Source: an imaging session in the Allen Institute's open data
# Shallow, deep, shallow: a flashed picture sets off three waves in visual cortex

In this mouse's primary visual cortex, one brief picture sets off three waves of activity, each carried largely by different excitatory neurons. Small cells about 175 µm below the surface peak first, some 140 ms after the picture appears. Larger cells 100 µm deeper peak at 230 ms. Then, after the picture has vanished, a second set of shallow cells fires at about 390 ms. From peak to peak, the delay across that tenth of a millimetre of depth is more than twice the delay between primary cortex and the next visual area.

The mouse was seeing these pictures for the first time, and was supposed to lick whenever one replaced another. It missed most of the changes. Its cortex registered them just as well when it missed, and the outcome was far better predicted by whether the animal had already begun to slow its running.

## The circuit and the experiment

Primary visual cortex (V1) receives the eye's signals through the thalamus. In the textbook scheme they arrive mainly in layer 4 and pass to layers 2/3 and 5, and from there to higher areas such as the neighbouring lateromedial area (LM). Excitatory neurons carry the message, while local inhibitory neurons, unseen here, regulate its size and timing.

The animal was a 144-day-old female whose excitatory neurons made the calcium indicator GCaMP6f. A two-photon microscope followed 656 cells in six planes, about 11 times a second. V1 contributed 283 cells at a nominal depth of 175 µm, 161 at 275 µm and nine at 375 µm. LM contributed 44 at 75 µm, 91 at 173 µm and 68 at 275 µm. "Activity" below means abrupt calcium rises, a proxy for bursts of spikes that misses weaker firing and so sharpens contrasts. Flashes fell at varying moments within the imaging cycle, so average timing can be resolved more finely than one frame.

For an hour, a natural photograph flashed for 250 ms every 750 ms. It repeated several times and then changed to another of a set of eight. A lick 150 to 750 ms after the change earned water, while a premature lick aborted the trial and postponed the change. There were 208 changes, and 166 flashes were left out without warning. The mouse had learned the task with other pictures and had met such omissions before. Five minutes of grey screen preceded and followed the task, and ten showings of a 30-second film ended the session.

As is usual in this preparation, cells were choosy. Of the 656, 381 (58%) reliably distinguished among the pictures, and 73% of those gave more than half their best response to only one picture. All measurements below come from this one session; other work and guesses are marked as such.

## 1. Deeper cells peak much later

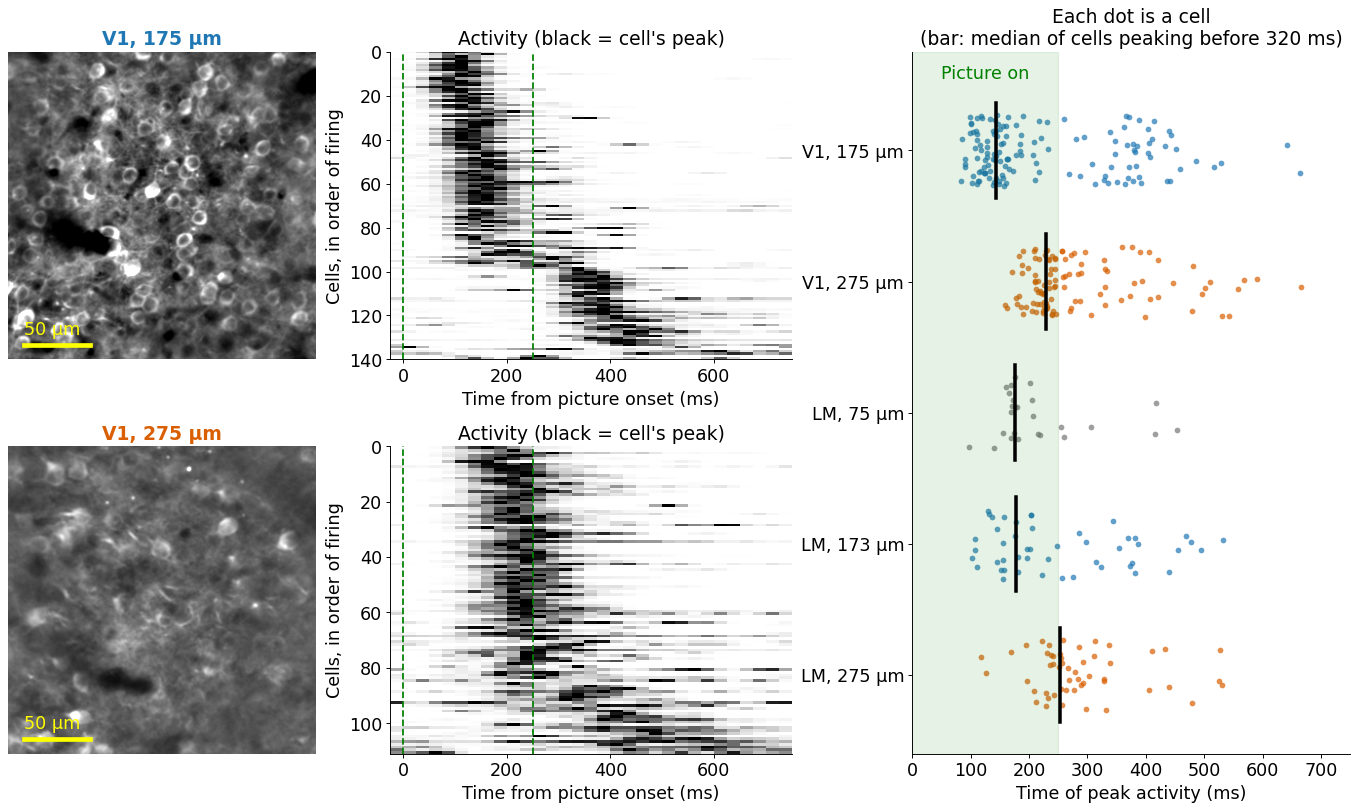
*Left: the two main V1 planes. Middle: selective cells responding to their preferred picture, ordered using half of the presentations and displayed using the other half. Dashed lines mark picture onset and offset. Right: peak times in five planes.*

Most selective cells peaked within 320 ms of picture onset and can be called onset cells. In V1 at 175 µm, 98 such cells peaked at a median of 143 ms. At 275 µm, 81 peaked at 230 ms. The lag was 87 ms (95% interval 76 to 96), and the populations barely overlapped. Of 140 selective shallow cells, 77 peaked before 180 ms, against five of 111 deep cells. Each cell kept its place in the order, with peak times from separate halves of the presentations differing by a median of 26 ms.

LM repeated the pattern. Its onset cells peaked at 175 ms in the uppermost plane, 178 ms at 173 µm and 253 ms at 275 µm. At matching depths LM trailed V1 by only 23 to 35 ms. Shallow cells of the higher area therefore peaked about 50 ms before the deep cells of V1.

A lag so close to one imaging frame invites suspicion. But the two V1 planes were scanned together, and small jolts of the brain appeared in both in the same frame. The lag held for all eight pictures, during running and standing, when the brain moved least, and among cells of similar size or response strength. Its size does depend on the measure. The fluorescence of deep cells began to rise only about 35 ms after that of shallow cells. It reached half height about 60 ms later, or about 50 ms later before removal of the background glow from surrounding fibres. The deep cells thus start somewhat later and then take longer to peak.

The order is surprising at these depths. In other work, 150 to 250 µm falls within layer 2/3 and layer 4 lies near 350 µm (O'Herron and colleagues, 2020), so the deeper cells should be closer to the input. The tissue offers a clue. The fast V1 plane was packed with small, round cells about 12 µm across. The slow plane held sparser cells of about 14 µm, with visible dendrites. LM showed the same contrast, 13 against 16 µm, and its 75 µm plane was already full of cell bodies, where the nearly empty layer 1 would be expected.

One guess is that the planes lay deeper in the layering than their labels suggest, with the fast cells in or near layer 4 and the slow cells in upper layer 5. No histology is available to confirm this. In either case, a lag that grows from 35 to nearly 90 ms is too long for a single synapse. The deep cells probably need sustained or recurrent input before they burst, although their slightly slower calcium signals could account for part of the delay.

## 2. A separate group marks the picture's disappearance

In the shallow V1 plane, 42 of the 140 selective cells (30%) formed the third wave. They peaked at a median of 386 ms, which is 136 ms after the picture went off and almost the same delay that their neighbours showed after it came on. While their preferred picture was on the screen, their activity was only 5% of what followed. Cells fell into the same early or late group in both halves of the presentations 93% of the time.

These cells needed the picture itself. When a flash was omitted, their activity at the usual moment dropped to 8% of normal, so they were not simply keeping the rhythm. They lay scattered among the early cells with no detectable clustering. Late cells also occurred at 275 µm, but there they formed a long tail with no distinct second peak.

Being late was partly a property of the pairing between cell and picture. Of 31 shallow cells that also answered a second picture, nine switched between early and late. That fits a simple mechanism. When a picture gives way to grey, its dark patches brighten and its bright patches darken, and a cell tuned to the opposite contrast receives its preferred stimulus at that instant. Rebound from inhibition could do the same. Responses after picture offset have been noted in this task (Garrett and colleagues, 2020). Because flash duration never varied, a fixed long delay from onset cannot be strictly excluded.

## 3. Repeats fade within a second, and fade further over twenty minutes

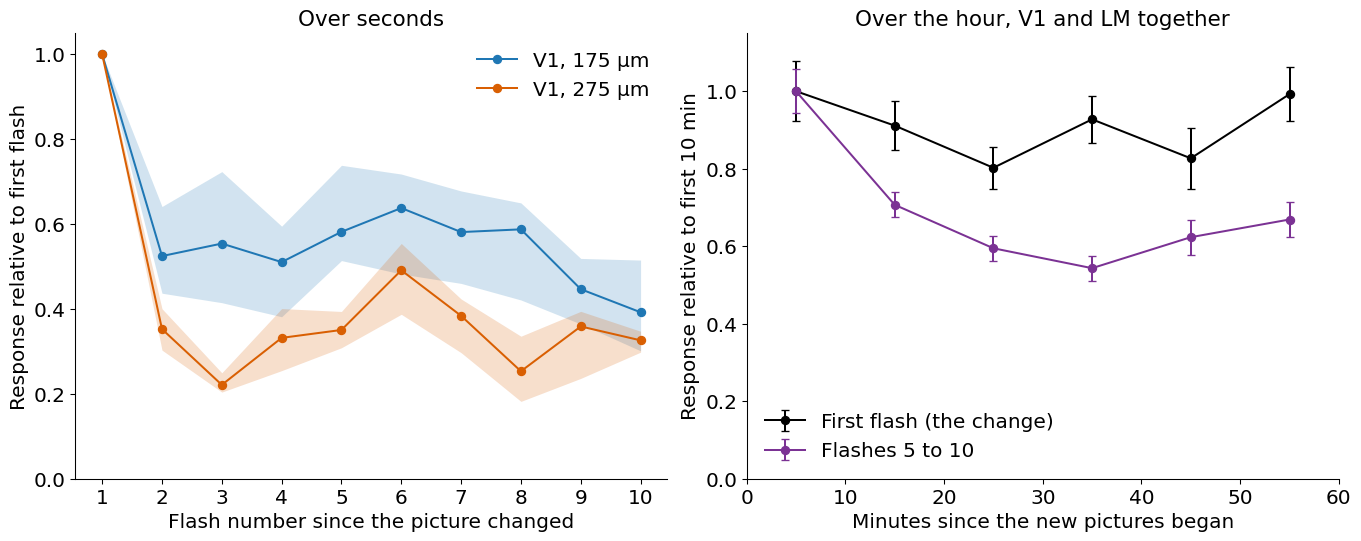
*Left: median response of V1 onset cells to successive flashes of their preferred picture. Right: responses to the preferred picture, as a change or a repeat, across the hour. Bands and bars show about one standard error.*

The median selective cell answered the second flash of its preferred picture with 48% of its first response, and flashes five to ten with 50%. Nearly all the loss thus occurred in one step. It was not universal, since 27% of cells responded more to the later flashes, about one cell in ten reliably so. Such adaptation is standard, and modelling suggests that depressing synapses can provide the short memory this task needs (Hu and colleagues, 2021).

The slow V1 cells seemed to adapt more than the fast ones, keeping 34% of their response against 63%. This difference is tentative. Measured as continuous fluorescence, which includes smaller signals, both groups kept more, 69% and 86%, and were no longer reliably different.

A second, slower process unfolded over the hour. After the first ten minutes, cells' responses to repeats of their preferred picture were 37% smaller (95% interval 28 to 44%). Their responses to changes fell by only 11%, an amount indistinguishable from zero. Their response to a change therefore grew from 1.7 to 2.4 times their response to a repeat. Most of this shift was complete within twenty minutes. Continuous fluorescence showed a milder version, with repeats falling by roughly 20%. Only preferred pictures were spared in this way: summed over cells of every preference, activity fell by about a quarter for changes and by 40% for repeats.

Bleaching or drifting focus should have weakened a cell's responses to changes and repeats alike. The decline also survived allowance for running, pupil size and licking, and repeats recovered only slightly when the mouse hit more changes again late in the hour. The circuit may get better at suppressing a repeated picture while the cells tuned to it remain ready to announce its return.

Other work found that VIP interneurons, which release excitatory cells from inhibition, are driven by novel pictures and not by familiar ones (Garrett and colleagues, 2020). A fading of that release is a plausible cause. Without a familiar-picture session for comparison, however, this could also be ordinary settling into the task.

## 4. Cortex reports the changes that the mouse misses

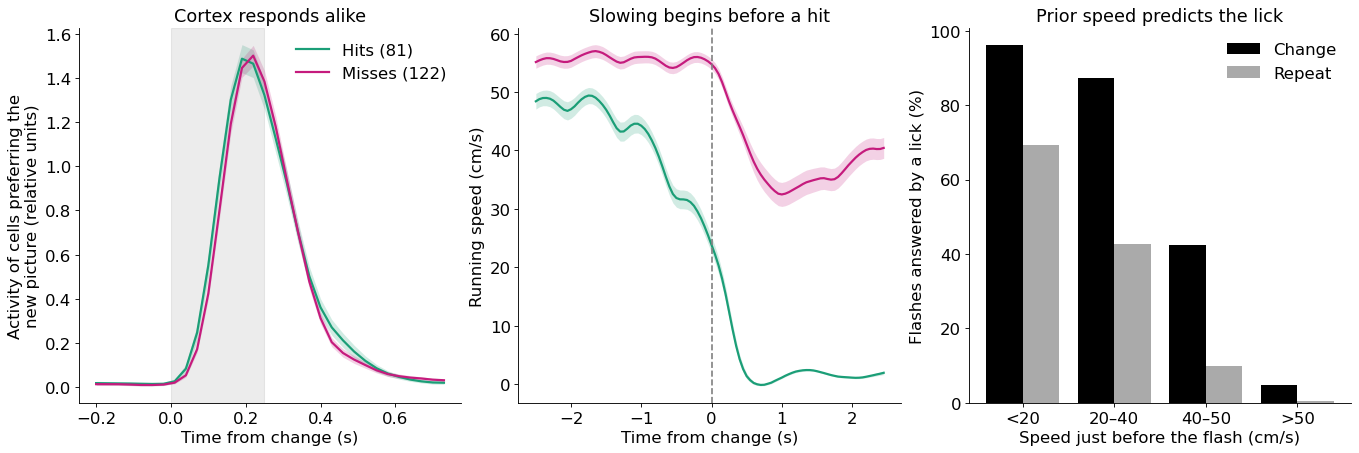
*Left: onset cells respond alike to hit and missed changes. Middle: mean running speed around the change. Right: the chance of a lick depends on speed before the flash, and on whether the picture changed.*

The mouse licked in time for 81 of 203 scored changes (40%). That was not reliably more often than for sham changes, when the picture simply repeated (eight of 28, or 29%). It hit 20 of 29 changes in the first ten minutes, only 12 of 87 in the next twenty, and 37 of 56 in the last twenty.

The recorded cells showed no such lapse. Their first 350 ms of activity identified the new picture, in trials held out for testing, on 99% of hits and 100% of misses. It distinguished a change from the preceding repeat with about 92% accuracy, flagging 85% of the hit changes and 93% of the missed ones. The onset cells' response on hits was 1.03 times that on misses (95% interval 0.93 to 1.13). Neither area, and neither V1 depth, showed a reliable difference.

What differed was the body. This mouse ran for 85% of the task and came almost to a halt to lick. In the quarter second before a change, its median speed was 28 cm/s on hits and 58 cm/s on misses. It hit 65 of 72 changes that arrived while it was moving below 40 cm/s, and five of 105 that arrived above 50 cm/s. Prior speed ranked a randomly chosen hit and miss correctly 95% of the time. The strength of the cortical change signal did so 52% of the time, about chance. The full pattern across cells reached 77%, but it did nearly as well before the change and mostly reflected running.

The mouse seems to have been guessing when a change was due, slowing in advance and often licking regardless. Premature licks aborted 387 of its 623 trials. Vision still mattered. At 20 to 40 cm/s it licked after 87% of changes and 43% of repeats. Even on the 100 misses at full speed, it slowed by a median of 12 cm/s, against 3 cm/s after repeats. On 28% of these it licked in the 750 ms after the deadline, against 9% after repeats. Stronger cortical responses went with harder braking (rank correlation 0.34, or 0.27 after allowing for picture, time, speed and pupil), although that link was an exploratory finding.

Some misses were therefore changes that reached behaviour too late. The bottleneck probably lay beyond these cells, in readiness to stop and lick. One caution is that running raised responses to repeats by about 40%, so the lower speed on hits could conceal a modest attentional gain.

## 5. Eighteen cells fill the gaps

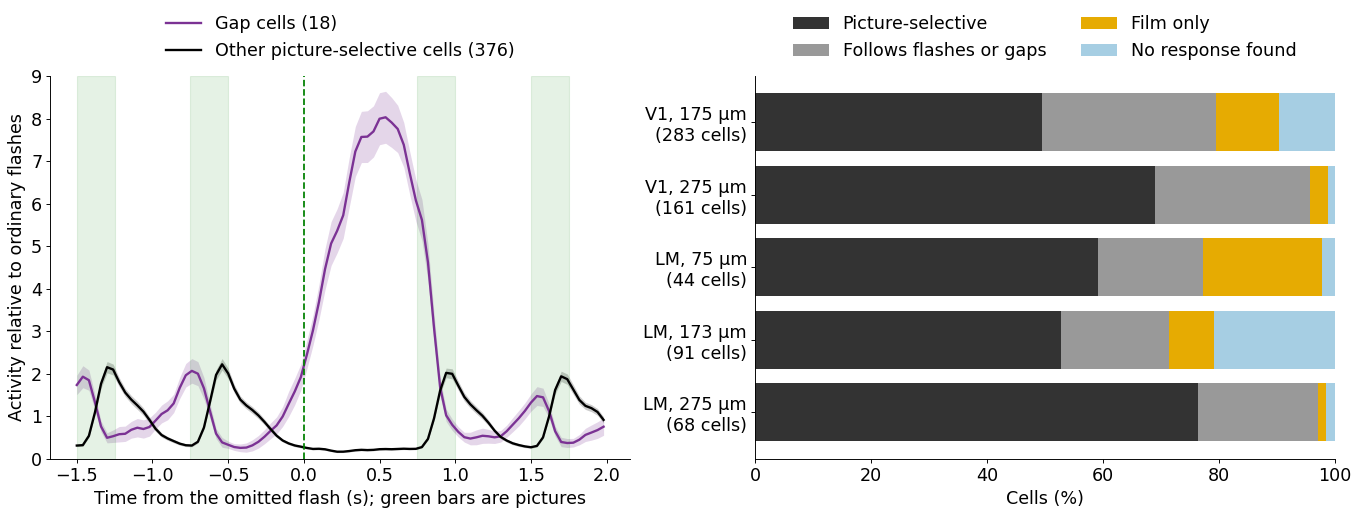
*Left: activity around an omitted flash. Right: what the cells in the five well-populated planes responded to.*

When a flash was omitted, most cells fell quiet. Eighteen (2.7%) clearly did the opposite, raising their activity about sevenfold and producing 64% of all the activity detected in the gap. The response was dependable: of 15 cells picked out using half of the omissions, 14 responded in the other half. It also strengthened, by about two-thirds from the first ten minutes to the last. It was intermittent from trial to trial, with the typical cell firing on a quarter of omissions. It persisted when the mouse ran on without licking, and brain motion was no greater than usual. Five of the 68 deep LM cells behaved this way, against at most one of the 91 just above them, and examples occurred in all the remaining planes.

These cells might be taken for detectors of a broken prediction, yet their activity began to climb before the missing flash was due. It climbed toward the end of ordinary grey intervals too, and each picture cut it off. An omission let the climb continue to a peak about half a second later. The simplest reading is that pictures inhibit these cells and grey releases them.

Steady release is not the whole account, because together they were 3.7 times as active in a gap as during minutes of uninterrupted grey. A transient rebound or a learned expectation could supply the excess. Similar ramps are known in VIP interneurons viewing familiar pictures, and are rare in excitatory cells (Garrett and colleagues, 2020). Here a few excitatory cells produced them with pictures less than an hour old, in a mouse that already knew the rhythm.

## 6. Many silent cells were waiting for another stimulus

Beyond the 381 selective cells, 170 followed the rhythm of flashes or gaps without a demonstrable picture preference, some perhaps only through the background glow. That left 105 with no detectable response to the task's stimuli. The film reliably drove 53 of them, and their median rate rose from 0.5 calcium events per minute in the task to 4.6 in the film. Conversely, only 53% of the picture-selective cells responded reliably to the film, though ten showings would miss weak responses. Silence in one setting probably reflects narrow tuning and a small sample of scenes.

Just 52 cells (8%) gave no detectable response to anything shown. They were alive, producing a median of 57 events over the session. They were concentrated in the small-celled planes near 175 µm, making up 46 of 374 cells there (12%) against three of 229 at 275 µm (1%). Responsiveness also rises with depth in experiments using gratings (O'Herron and colleagues, 2020). Here the deeper planes had less measurement noise and may have yielded only their more active cells, so the contrast could be exaggerated. Neurons that never fired would largely have escaped notice.

## 7. Neighbours barely resemble each other

Among the fast, shallow V1 cells, position said nothing about picture preference. The correlation between two cells' responses across the eight pictures averaged 0.01 to 0.02, whether they lay 15 to 50 µm apart or more than 200 µm apart. At 275 µm, close neighbours looked slightly alike, at about 0.06 against 0.02 for distant pairs. That difference was borderline, and it disappeared in continuous fluorescence cleared of the background glow. Deep LM showed a similarly fragile trend. Cells lying almost directly above one another in the two V1 planes had an equally faint resemblance, which shared light could produce. There was thus no convincing sign of patches or columns for picture preference.

Shared preference did go with shared fluctuations from flash to flash. Shallow V1 cells preferring the same picture correlated at 0.014, against 0.003 for cells preferring different pictures. For deep cells the values were 0.027 and 0.008. Pairs spanning the two depths matched the shallow figures. All these correlations are small, but the deep cells shared about twice as much as the shallow ones.

Taken together, the deeper cells were later, more often responsive and somewhat more inclined to fluctuate together. That is what one would expect if each pooled input from many fast, nearly independent cells. This remains a guess, since firing order does not establish a connection, and shared light from nearby dendrites could add to the correlations. The order itself is the firm result: among this mouse's onset cells, lying at 275 µm instead of 175 µm delayed the peak more than lying in LM instead of V1.

